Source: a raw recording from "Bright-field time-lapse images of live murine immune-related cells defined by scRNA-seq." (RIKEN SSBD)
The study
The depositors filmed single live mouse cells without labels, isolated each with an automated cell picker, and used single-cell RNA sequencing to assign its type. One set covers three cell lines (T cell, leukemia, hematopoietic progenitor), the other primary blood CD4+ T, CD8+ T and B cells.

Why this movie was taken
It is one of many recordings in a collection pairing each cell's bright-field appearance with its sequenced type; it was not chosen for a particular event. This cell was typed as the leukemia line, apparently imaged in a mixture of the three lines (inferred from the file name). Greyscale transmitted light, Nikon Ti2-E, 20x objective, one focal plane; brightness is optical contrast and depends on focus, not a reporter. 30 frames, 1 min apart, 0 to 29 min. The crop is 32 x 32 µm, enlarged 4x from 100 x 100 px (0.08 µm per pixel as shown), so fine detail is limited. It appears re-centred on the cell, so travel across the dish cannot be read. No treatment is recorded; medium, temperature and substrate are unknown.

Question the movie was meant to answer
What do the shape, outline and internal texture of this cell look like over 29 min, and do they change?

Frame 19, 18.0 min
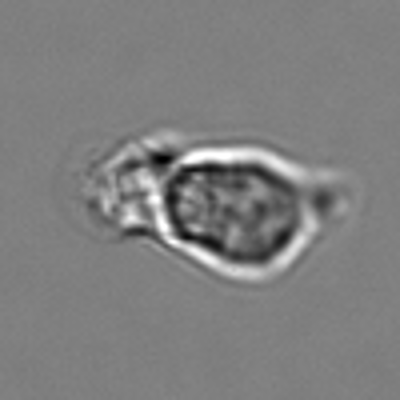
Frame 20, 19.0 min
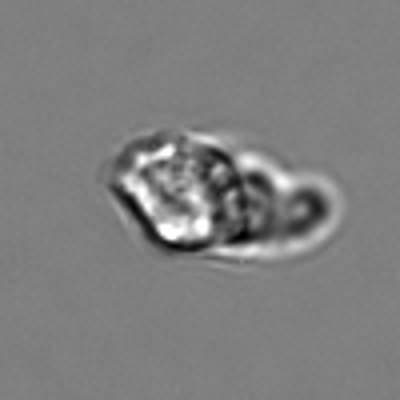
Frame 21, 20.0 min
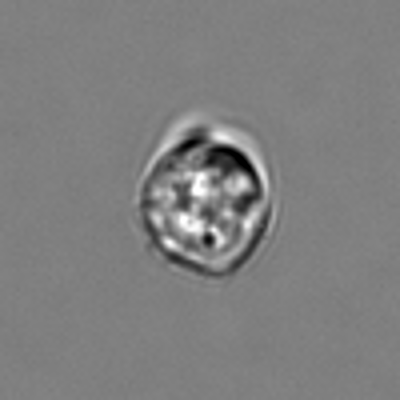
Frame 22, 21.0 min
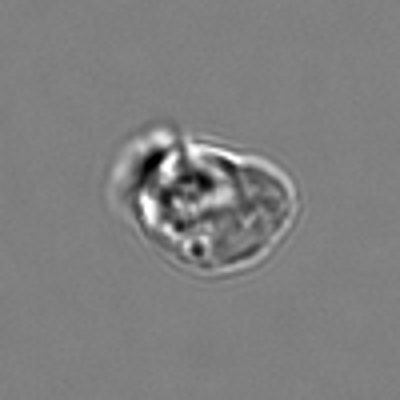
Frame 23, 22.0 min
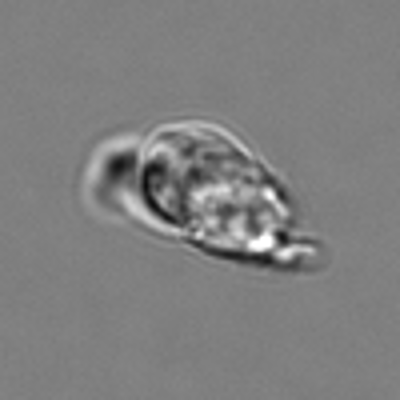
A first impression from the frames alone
The cell may stand up on one end, so compact frames would be end-on views of a still-polarized cell. Seen: at 0, 20 and 24 min the outline is only about 12 µm and a blurred cap sits on one side. The rim turns thin or dark and the contents become coarse and bright. At 19 min one compartment has the dark-rimmed, bright-content look and the tail keeps a bright rim, as if the cell straddles the focal plane. At 22–23 min the lobe looks much as usual (blurred, dark core) although the body's contrast differs from 9–14 min, which is not what uniform focus drift most simply predicts. Inference: the long axis tips toward vertical and back, perhaps pivoting on an adhesive end, and polarity is hidden instead of lost. The notes raise tipping frame by frame. The new point is that 18–22 and 23–26 min can each be read as one tip-and-return.

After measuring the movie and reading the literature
Leukemia cell may tilt up, looking round
In one filmed mouse leukemia cell, two of the three frames where it looks like a small round disc show its body and its blurred end on opposite sides of the focal plane, which suggests a tilted cell more than a simply rounded one, although height was never measured.

The deciding tests are missing: no neighbour in the crop to check stage focus, no height or z-stack, no z-calibration, and re-centring hides whether an end is anchored. What follows concerns one cell.

For most of the movie the cell is a round body with a blurred lobe or tail. At 0, 20 and 24 min it looks like a small disc of 116-131 µm² (median 171), with a dark or thin rim and bright, coarse contents. It may have rounded up, gone out of focus, or been seen from its end.

The useful evidence is that its two ends can differ in focus sign. The lobe-side rim is bright in 30 of 30 frames; the opposite side is negative in 12, and the contrast is clearly opposite in 5 (3, 19, 20, 24 and 25 min), including 2 of the 3 disc frames. The 0 min disc is weak. At 19 min both looks share one outline. Stage focus alone should turn both ends together, as a simulated lying cell does. A simulated raised body above a low lobe resembles the disc, but does not reproduce the positive lobe-side rim (-4 against +34 to +43). Body-high, lobe-low also depends on assumed optics.

Several measurements go against a strong claim. The lobe side weakens in dark-rim frames (p 0.002) and lobe texture rises (p 0.024), though core darkness does not detectably change. Lobe positions were marked by eye. The area-rim correlation also occurs in round cells that do not tip, body diameter differs by no more than halo bias, and episodes are not clustered (p 0.14). The body seems only partly down at 21 min and the blurred end changes sides between 17 and 20 min, so neither two clean tips nor one pivot is shown.

The body flip with a small outline recurs in 1 of 5 other movies (1 of 3 leukemia cells), at 16 min in plate9_27, beside a particle whose contrast stays the same, though that particle's sensitivity to focus is unproven. A low lobe under a flipping body recurs in 0 of 5.

Could the recording produce it? In part: one focal plane flattens height, halos alter apparent area, one-minute sampling hides the movement. Defocus of the whole field does not readily produce opposite signs inside one cell.

I conclude that tilt or uneven rise is likely here, whereas end-on posture with polarity kept is possible and untested. The record does not mention it. The nearest paper opened, PMC8058417, describes T cells with front detached and rear attached; reversible tilt mimicking rounding in a leukemia cell was not found in ten searches.

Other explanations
1. Rounding with the lobe mostly withdrawn and the round body sitting higher, a small low cap remaining. For: only a small cap at 20 and 24 min; 0 min asymmetry is weak; no size test separates it, since a small absorbed lobe changes diameter by a few percent and halo bias is as large. Against: 10, 13, 14 and 29 min have similar body outlines with the opposite rim sign; 19, 22 and 23 min show a gradient along a still-elongated cell. About 25%; not excluded.
2. Whole body lifts while a low end trails, without axis rotation. Rim sign reports height, not angle. About 20%; overlaps the favoured reading and is not separable here.
3. Stage/autofocus shift as sole cause. Against: opposite signs within one frame in 5 of 30; a simulated lying cell refocused lower turns dark on every side, lobe side -37 to -42. In plate9_27 a particle keeps SD 16.5, 16.5, 16.6, 16.1 at 14-17 min across the flip; but this particle never visibly defocuses, is cut by the crop edge in some frames, and its sensitivity is unproven. No such reference exists in the main movie. About 7%.
4. Change of refractive index or granules: reverses within minutes; under 3%.
5. Two overlapping cells: outline stays connected; under 3%.

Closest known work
Nearest: PMC8058417 (opened): human effector T cells; citing Hornung 2020 (not opened), a bistable system including front detached and rear attached, with lamellipods loosely attached on VCAM-1. Same: a polarized leukocyte with one end free. Differs: T cells, known ligands, flow. Left as possibly new: reversible tilt in an untreated leukemia cell that mimics rounding in single-plane film; attachment was not testable here.
PMC3305346 (opened): Dictyostelium adhering at the back extend over a cliff edge and swing back and forth. Differs: amoeba, chemoattractant, engineered edge.
PMC11520405 (opened): motile immune cells intermittently go out of focus and this confounds segmentation. Differs: phase contrast, an error to repair.
PMC7010256 (opened): some round-looking chronic lymphocytic leukemia cells have polarized markers. Differs: molecular polarity, not tilt.
PMC3928359 (opened): bright-field phase response changes sign through focus; a bacterium standing above the coverslip is resolved. Optical principle only.
PMC3428288 (opened): the terms searched gave no relevant passage.

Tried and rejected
Volume from a body of revolution: falls from about 1,400 to 855-990 µm³, but halo width inflates bright-rim frames; not used. Area-rim correlation as a tilt sign: rejected, because non-tipping round cells show it (rho 0.63 and 0.40). Elongation-rim correlation: absent in plate9_27 and plate14_44. Dark-rim fraction alone: fires on near-focus plate15_38. Body diameter: difference within halo bias. Temporal clustering: not significant. The simulated case "rounded, +4.5, focus 4" failed segmentation and stopped the script; the same near-focus problem makes the standing case at focus 4 (D 9.1) unreliable.

